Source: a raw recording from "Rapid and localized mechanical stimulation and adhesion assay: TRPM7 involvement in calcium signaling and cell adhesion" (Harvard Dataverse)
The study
The authors vibrate the soft gel beside single human umbilical vein endothelial cells (HUVECs) with a glass probe and follow intracellular calcium. One series varies the gel coating; the other compares siRNA against the ion channel TRPM7 with non-targeting siRNA.

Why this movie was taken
It is one of many single-field recordings collected to compare conditions, not chosen as an example. This cell received non-targeting control siRNA 2 days earlier and sits on fibronectin-coated 20 kPa polyacrylamide at 37 C. Left: DIC. Right: same field, YPet/ECFP ratio of the Cameleon calcium sensor (higher = more calcium), log colour scale: blue <=1.5, cyan 2.0, green 2.7, yellow 3.7, red >=5. Brightness follows sensor fluorescence; colour in dim areas is unreliable. 33 frames over 803 s, unevenly spaced: every 30 s to 210 s, a pause, then from 362 s about every 6-14 s, and every 30 s from 473 s. The single stimulus (about 207 Hz, brief, probe about 6 µm from the cell edge, then lifted) fell in the pause between frames 8 and 9; it is not filmed and the probe position is not logged. 40x widefield; pixel size not recorded (about 0.4 µm, inferred). Fluorescence was smoothed and background-subtracted, with no bleach or drift correction.

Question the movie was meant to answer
Does the calcium ratio in this control cell differ before and after the stimulus, and if so where, by how much and with what time course?

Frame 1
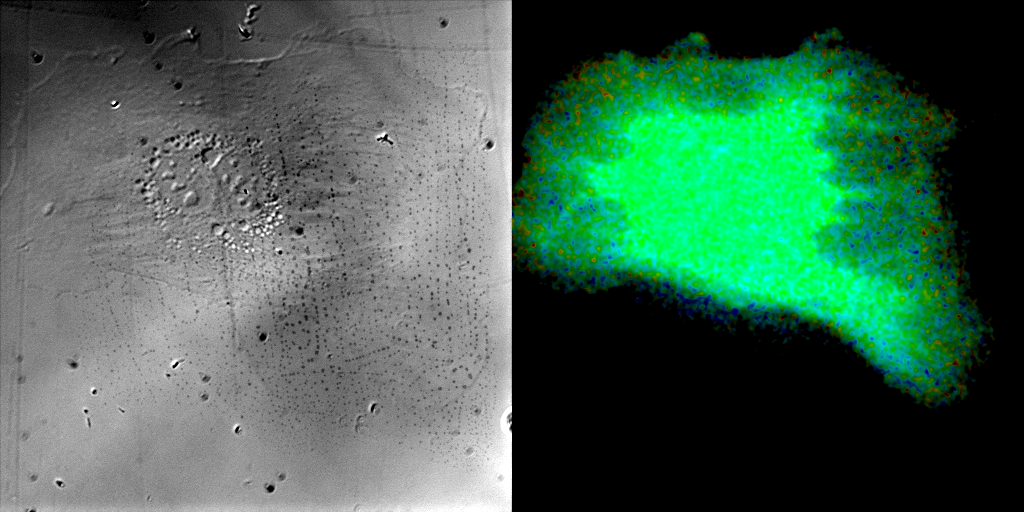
This is a single endothelial cell spread on soft, fibronectin-coated gel, where integrin adhesions couple the matrix to a contractile actin cytoskeleton. Endothelial cells hold resting cytosolic calcium near 100 nM by pumping it out across the plasma membrane and into the ER. Force can raise it, through mechanosensitive channels or through IP3-triggered ER release. Calcium binding folds Cameleon and increases FRET, so the YPet/ECFP ratio reports free calcium. Shaking the gel nearby should load the cell mainly through its adhesions. Non-targeting siRNA should leave TRPM7 expression intact, making this a control for whether that load evokes a calcium signal.

The cell looks well spread and unstimulated. It appears binucleate: DIC shows two abutting nuclei, each with several nucleoli, ringed together by refractile granules, probably lipid droplets or vesicles. A broad, thin lamella has a ruffled margin on one side, and a blunt extension reaches out from the opposite side, edged by a thin rim that DIC shows but the sensor barely fills. Across the thick, bright cell body the ratio is nearly uniform at about 2.4, with no hotspot or wave, consistent with a quiet baseline, although one frame cannot exclude slow oscillation. The speckled ratios in the thin periphery reflect weak sensor signal rather than calcium microdomains. The dotted rows continue beyond the sensor-defined cell, so they are probably not its adhesions or vesicles.

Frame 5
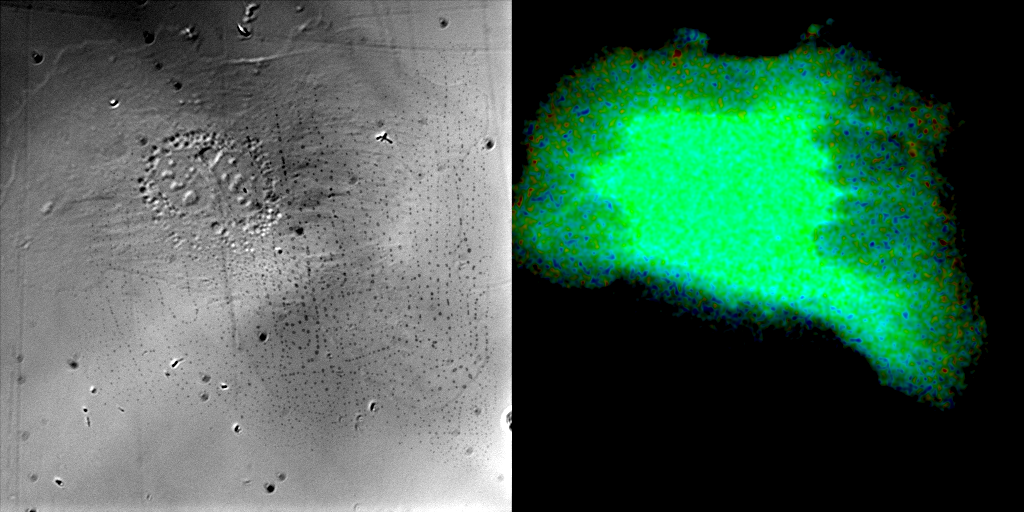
The cell holds its calcium steady before stimulation, so pumping and leak are probably near balance without repeated IP3-driven ER release. Across five frames the ratio stays near 2.4 in the thick body and near 2.3 in the bright base of the extension, with no wave or transient. This weakens the slow-oscillation possibility, although transients much shorter than the sampling interval could be missed; by the stated 30 s spacing, this frame is nearer 120 s. A pinpoint high ratio beside the thin lamella appears in only one frame and does not spread, so it is more likely a detector or debris artefact than a calcium puff.

The ruffled margin remains active: its small protrusions change shape, one thinning to a narrow strand, while the overall spread area barely changes. Local actin assembly and membrane retraction probably drive this, evidently without a detectable global calcium signal. The perinuclear granules also rearrange slightly, which may partly reflect focus.

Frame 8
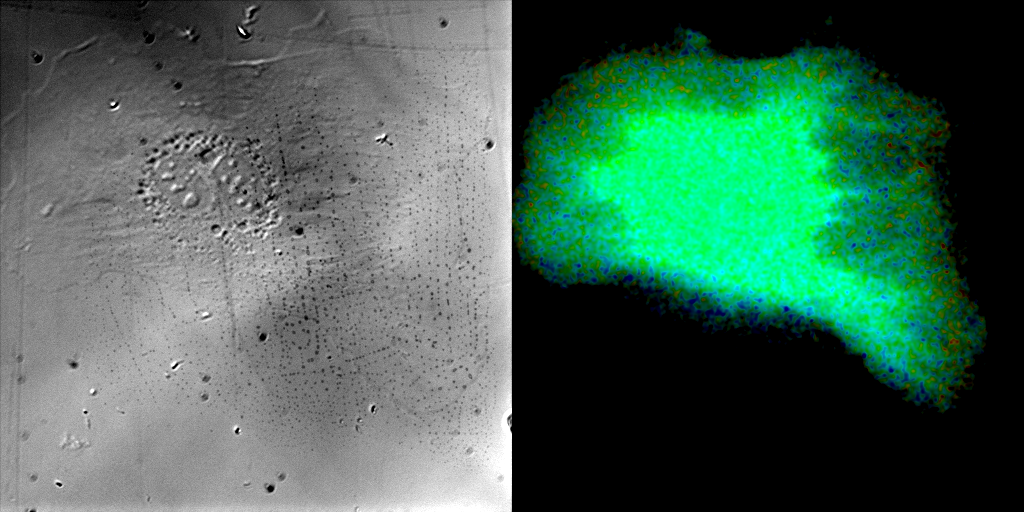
The cell reaches the end of its baseline, with no calcium transient in the sampled frames. By the stated spacing, this is frame 8, nearer 210 s and the last before the stimulus. The ratio has slipped slightly across the whole thick body, by about 0.06 from 2.4 since the start, with no wave front or focal source. Cytosolic calcium may be settling as pumps slightly outpace leak, but faster bleaching of YPet than ECFP would produce the same uniform decline. A response must therefore be judged against this shallow downward trend, not a perfectly flat baseline.

At the ruffled margin, the narrow strand is still present one sample earlier, then is almost gone from the sensor image, while the neighbouring protrusion persists. The strand probably retracted, although lifting out of focus or thinning below detection is possible. The cell is also slowly withdrawing elsewhere: since the start, its lower margin across from the extension has drawn in by roughly 3 µm and the extension's thin rim by 1-2 µm. Adhesions therefore still anchor most of the cell, but some edges are already letting go, with no visible calcium rise.

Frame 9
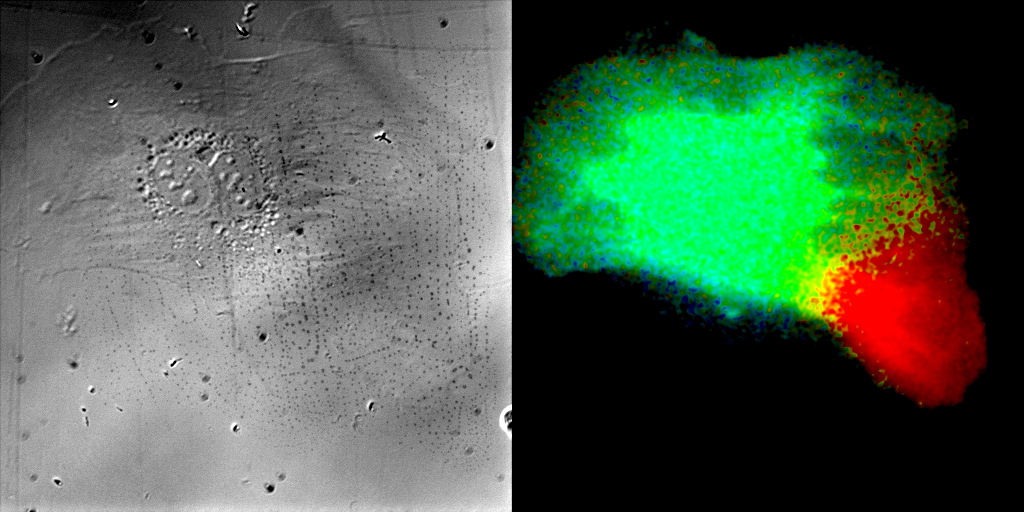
The cell now carries a steep, localized calcium rise in its extension and the adjoining thin lamella, in the first frame after the stimulus (nearer 362 s by the stated spacing). The ratio in the extension jumps from about 2.3 to at least 5, the top of the scale, so the true peak is hidden. It drops through the extension's neck to about 2.4 across the perinuclear body, less than 0.1 above baseline, and the far lamella is little changed.

This edge is too sharp for calcium that has equilibrated through the cytosol. Either a wave has been caught entering the body, or local entry is being balanced by buffering and pumping. Calcium probably entered near the probe, through mechanosensitive channels such as TRPM7 or a small membrane tear, perhaps amplified by IP3-driven ER release; one frame cannot separate these. The brighter extension and near-unchanged body argue against bleaching or focus.

The cell has also pulled in its edges during the unfilmed pause. In DIC the extension's thin outer rim has withdrawn by about 4 µm, averaging roughly three times its earlier speed, and the lower margin across the cell by about 5 µm. Fine striations just outside the extension's new edge look like retraction fibres. Actomyosin tension or broken adhesions could explain this, but whether it began with the stimulus or before it was not filmed.

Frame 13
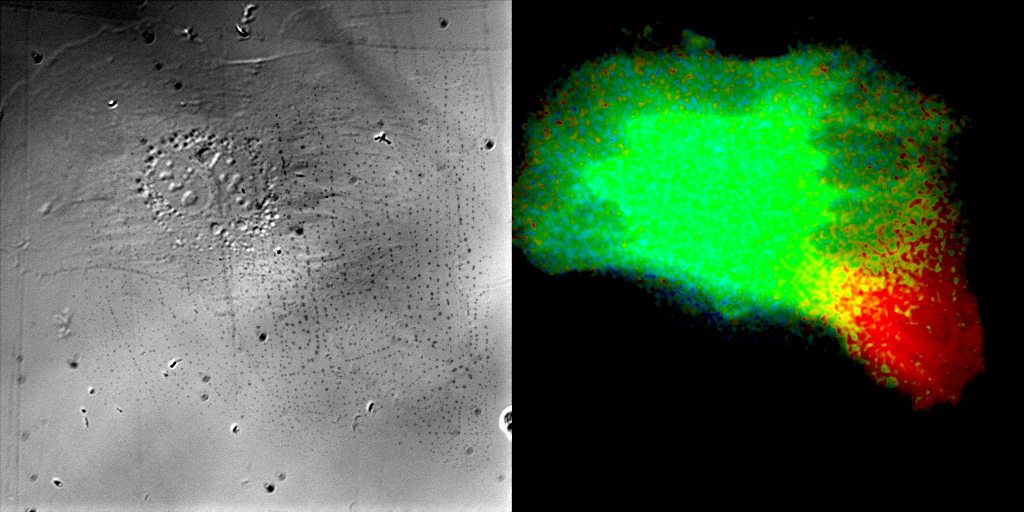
The cell is confining the calcium rise rather than converting it into a cell-wide wave. By the stated spacing, this is 26 s after the first post-stimulus frame. For the first 6-12 s the raised zone still pushes a little into the body, where the side next to the neck climbs above 3. Then the saturated zone shrinks by about 40% and draws away from the neck. The body rises gradually, from about 2.4 to 2.55, and the far lamella rises by a similar small amount, reversing the baseline decline. No regenerative front crosses the cell.

Calcium is probably diffusing inward while buffers, pumps and ER uptake remove it. A gradient this steep, lasting tens of seconds, suggests continuing but weakening entry at the extension, through channels or a resealing tear. In other HUVECs shaken this way, about 80% respond globally and 20% locally, and most become local when phospholipase C is blocked or ER stores are emptied [PMC3203865]. This cell fits the local class, so IP3-driven release probably stays too weak to spread.

The extension dims as its saturated zone shrinks, which falling FRET would explain; it is still brighter than before the stimulus, so sensor leakage need not be invoked.

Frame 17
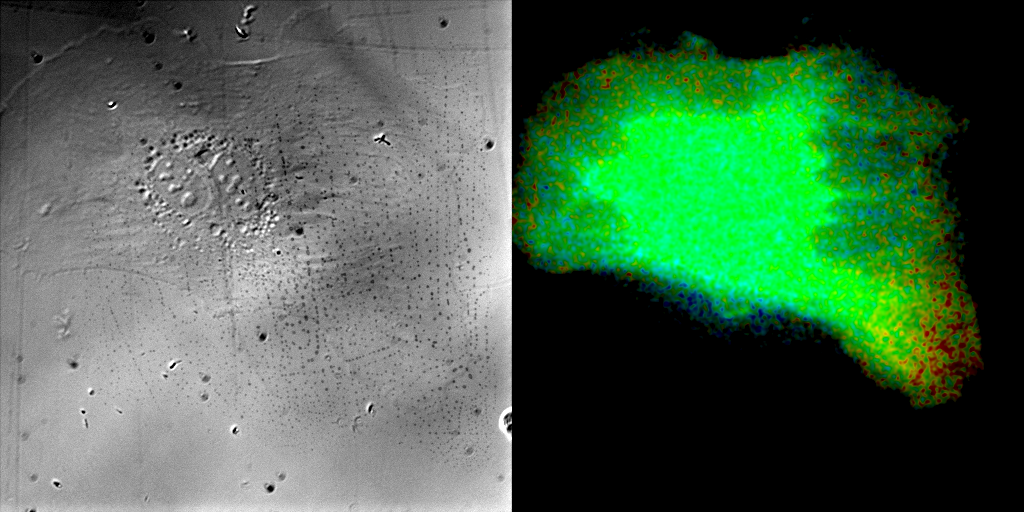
The cell is now clearing its local calcium load, with removal and inward diffusion outpacing whatever entry remains. Over roughly 35 s, judging from the stated spacing, the saturated zone retreats from the neck toward the outer edge. The neck falls from about 3.7 to 2.6 and the extension's inner and middle parts to about 3-3.5, while the tip still averages about 4 with scattered values near 5. The adjoining thin lamella loses its high ratios too.

That order fits a source near the outer margin, although the neck would clear first anyway because it drains into the large body. Entry probably fell as channels closed or a small tear resealed; laser wounds in other HUVECs reseal within about 30 s [PMC10161044], so either fits this time course. The body peaks near 2.6 about 35 s after the first post-stimulus frame, then slips to about 2.5, so calcium leaving the extension is diluted, buffered and probably pumped out or into the ER, without triggering a wave.

The extension dims as its ratio falls, back to near its pre-stimulus brightness, so falling FRET explains the dimming without sensor loss. Its outer edge has drawn in another 1-2 µm since calcium was highest, so slow retraction continues.

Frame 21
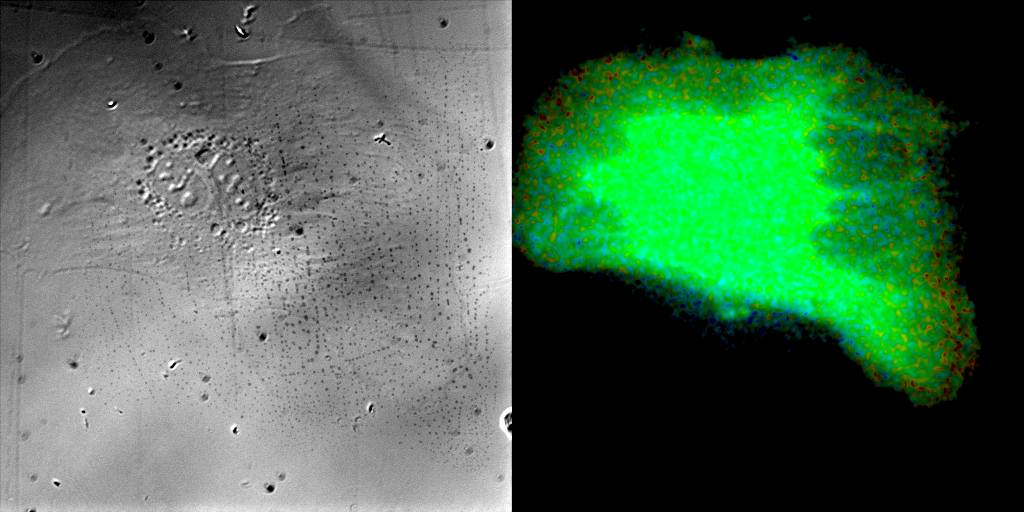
The cell has cleared most of the calcium from its extension, roughly 100 s after the first post-stimulus frame by the stated spacing. Clearance was uneven: the outer half of the extension lingered near 3.2-3.4 for several samples while the inner part slid from about 3 to 2.8, then about half of the outer half's remaining excess went in the last 14 s step, leaving about 2.6-2.8. The neck kept falling gently and never rose appreciably, so calcium did not push back toward the body.

Residual entry may have nearly balanced removal until it stopped, when channels closed or a small tear finished resealing, leaving pumps, ER uptake and diffusion to drain the rest. A near-saturated sensor could also delay the apparent fall at the tip, but less so farther in. High values remain along the outer rim, where the average is about 3, above its pre-stimulus 2.5.

The body stays near 2.5, so no delayed wave follows. The extension keeps its sensor, arguing against lasting rupture. Its edge goes on creeping inward, by about 2 µm since the first post-stimulus frame; nuclear and granule changes may reflect focus.

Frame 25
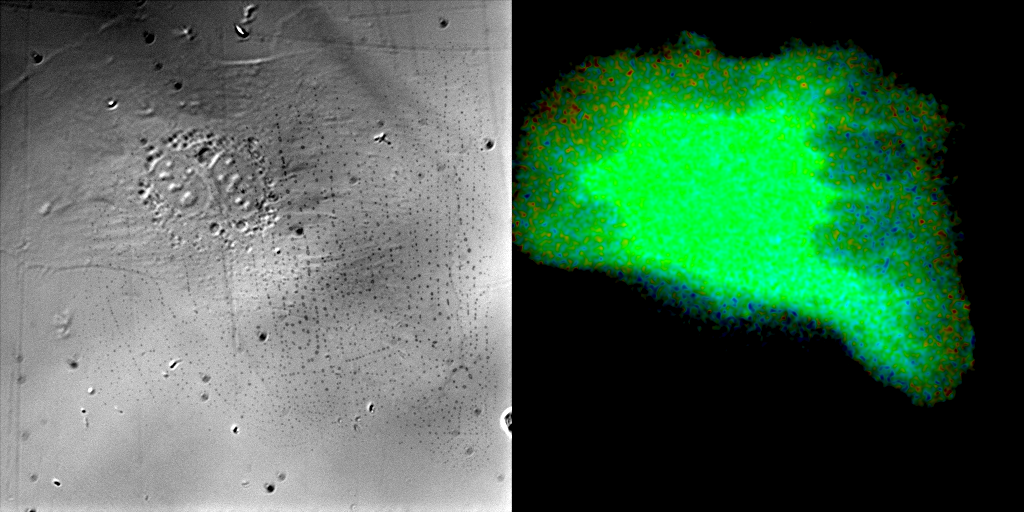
The cell has restored low calcium in its extension, roughly 200 s after the first post-stimulus frame by the stated spacing. The inner extension falls from about 2.6 to 2.4 over the first three or four samples, then levels off within 0.1 of its own pre-stimulus level of about 2.3. The outer rim clears last, losing most of its speckles near 5. That fading suggests the rim speckles were partly real residual calcium, not only weak-signal noise. It fits a source near the outer margin, though a thin, dead-end tip might also drain last.

Entry has evidently stopped or fallen below what removal can handle. The extension now sits slightly below the body's roughly 2.5, but it was also the lower of the two before stimulation, so this is a return to rest rather than a pump-driven undershoot. The body, by contrast, remains about 0.1-0.2 above its own late baseline. The opposite lamella changes little, so bleaching alone would not explain the local fall.

No delayed wave or second rise appears. The extension's outer edge draws in by about another 2 µm as calcium nears rest, so the retraction does not stop with the signal.

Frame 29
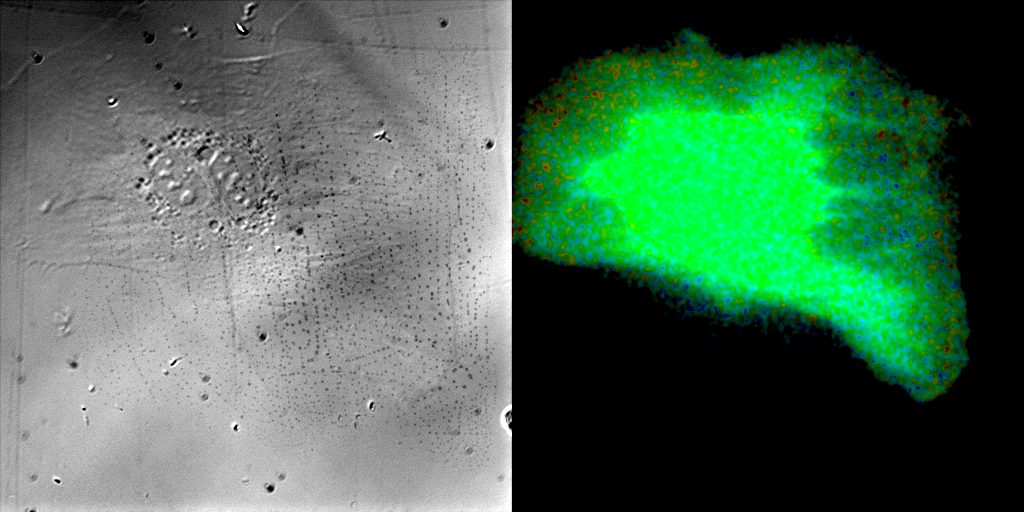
The cell is now holding its restored calcium level. From about 200 to 320 s after the first post-stimulus frame, by the stated spacing, the extension stays near 2.4 and the body near 2.5, with no second rise or delayed wave. The load therefore did not start oscillations in these samples, though brief transients could fall between them. The outer rim stays level near 2.65 with a few high speckles, so little further clearance is detectable and weak signal limits any reading there.

The extension stays close to its own pre-stimulus level. Its small deficit relative to the body was present before the stimulus and is best read as a fixed regional offset, widened because the body has stayed slightly high.

The extension's outer edge draws in by a further 2-3 µm, at a steady 1 µm or so per minute, and its border sharpens in DIC, with short fibres left outside it like retraction fibres. Steady withdrawal at resting calcium suggests adhesion turnover under sustained actomyosin tension rather than contraction driven moment by moment by calcium; sensor dimming is excluded because the DIC edge moves too.

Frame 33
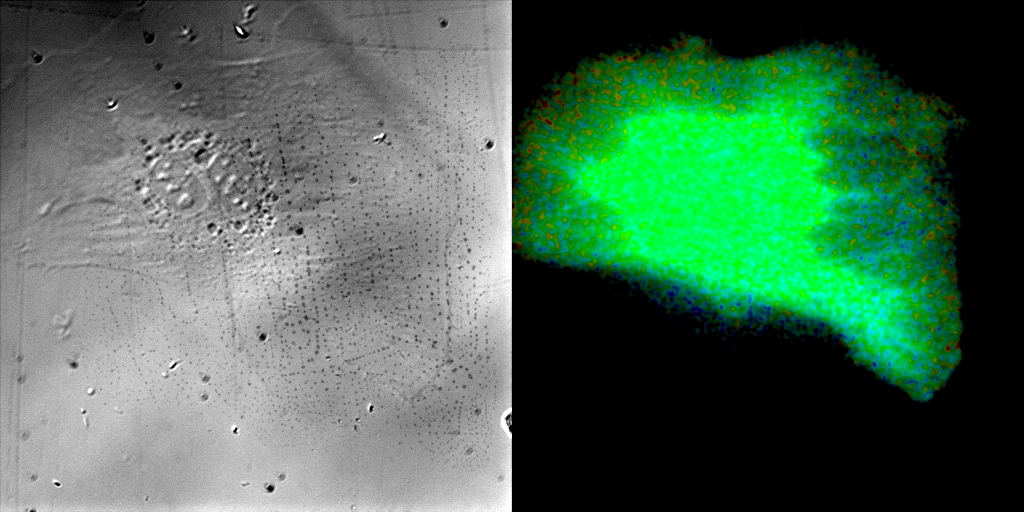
The cell ends the recording with calcium back at rest in its extension, about 440 s after the first post-stimulus frame. The extension stays near 2.3-2.4, its pre-stimulus level, and the body near 2.5, slightly above its own, with only frame-to-frame flicker and no second rise.

The extension's outer edge keeps drawing in by almost another 3 µm, about 9 µm since the first post-stimulus frame, while the opposite lower margin now holds still. The nuclei have shifted about 1 µm away from the extension. The cell is thus withdrawing mainly on the side that took the calcium load. Because this continues at resting calcium, adhesion release under lingering Rho-dependent tension, or ordinary edge turnover, seems likelier than direct calcium-driven contraction.

Overall, this control cell's ratio does differ after the stimulus: it at least doubled in the extension, rose by only about 0.2 in the body, and mostly cleared over 100-200 s. The onset and true peak went unseen. The pattern fits local entry followed by removal, but cannot separate TRPM7 from other channels or a resealed tear.

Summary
This apparently binucleate endothelial cell grips fibronectin through adhesions, while pumps and ER uptake keep cytosolic calcium low. From 0 to 210 s its body ratio stayed near 2.3-2.4, with no transient in the sampled frames. After the unfilmed stimulus, at 362 s, its extension and the adjoining lamella were at or above 5 while the body had barely changed. That steep gradient implies local entry, through channels or a small membrane tear, balanced by buffering and removal. A weak rise reached the body and far lamella, peaking about 35 s later, but no regenerative wave crossed the cell. Calcium fell below a ratio of 3 in the neck at about 405 s, the inner extension at about 425 s and the tip at about 465 s, and the extension neared baseline by about 560 s. The outer rim cleared last, which fits a source there but would also follow from drainage into the body.

The cell also retracted. The extension's edge crept in before the stimulus, withdrew about 4 µm during the pause, and lost about 9 µm more by the end, leaving fibres behind it. The extension's slight deficit relative to the body predates the stimulus, so it is not a pump undershoot.

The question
The movie answers this partly. The ratio clearly differs before and after the stimulus: frames 1-8 are quiet, and frame 9 (labelled 201 s) shows the extension at least doubled, from about 2.3 to 5 or more. The body rose by only about 0.2, or 10%, at its peak (frame 14). Frames 9-17 show the raised zone pushing slightly inward and then retreating, frame 21 (labelled 502 s) shows most of the clearance, and by frame 25 (labelled 602 s) recovery is nearly complete, about 200 s after frame 9.

Onset, rise time and true peak are unknown, because the stimulus fell in the pause and the scale saturates. With one cell, no sham and no logged probe position, the movie cannot prove causation or identify TRPM7. Three other control cells from the dataset differed widely: one rose throughout, one rose locally and briefly, and one barely changed.

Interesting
1. The calcium rise stayed confined for over a minute. In earlier work only about 20% of HUVECs shaken through the gel responded locally, but most did when ER stores or phospholipase C were blocked [PMC3203865]. Strong local removal, or ER release sites too insensitive to propagate a wave, could explain this. I am confident of the confinement but not the cause. Test it with calcium-free medium, SERCA or IP3-receptor block, and a membrane-impermeant dye to reveal a tear.

2. The body and far lamella kept a ratio about 6-7% above the late baseline to the end (frames 17, 25 and 33 against frames 5-8). This could be a reset resting calcium level, but uncorrected bleaching, background or focus is at least as likely, since a control cell with hardly any response also ended slightly high. My confidence is low. Test it with sham-stimulated cells, raw channel intensities and an end-point calibration.

3. The extension's outer edge retreated by about 13 µm between frames 8 and 33, roughly a fifteenth of the cell's length. It moved at about 0.5 µm per minute before the stimulus and 1-2 µm per minute from the pause onward, without slowing as calcium cleared. The far lower margin had been drawing in before the stimulus, but nearly stopped after it. A lasting switch in local tension or adhesion could explain this; earlier withdrawal that simply continued is the alternative. I am confident of the retreat but not of its link to the stimulus. Test it with sham cells, a membrane marker, traction microscopy and Rho-kinase inhibition.

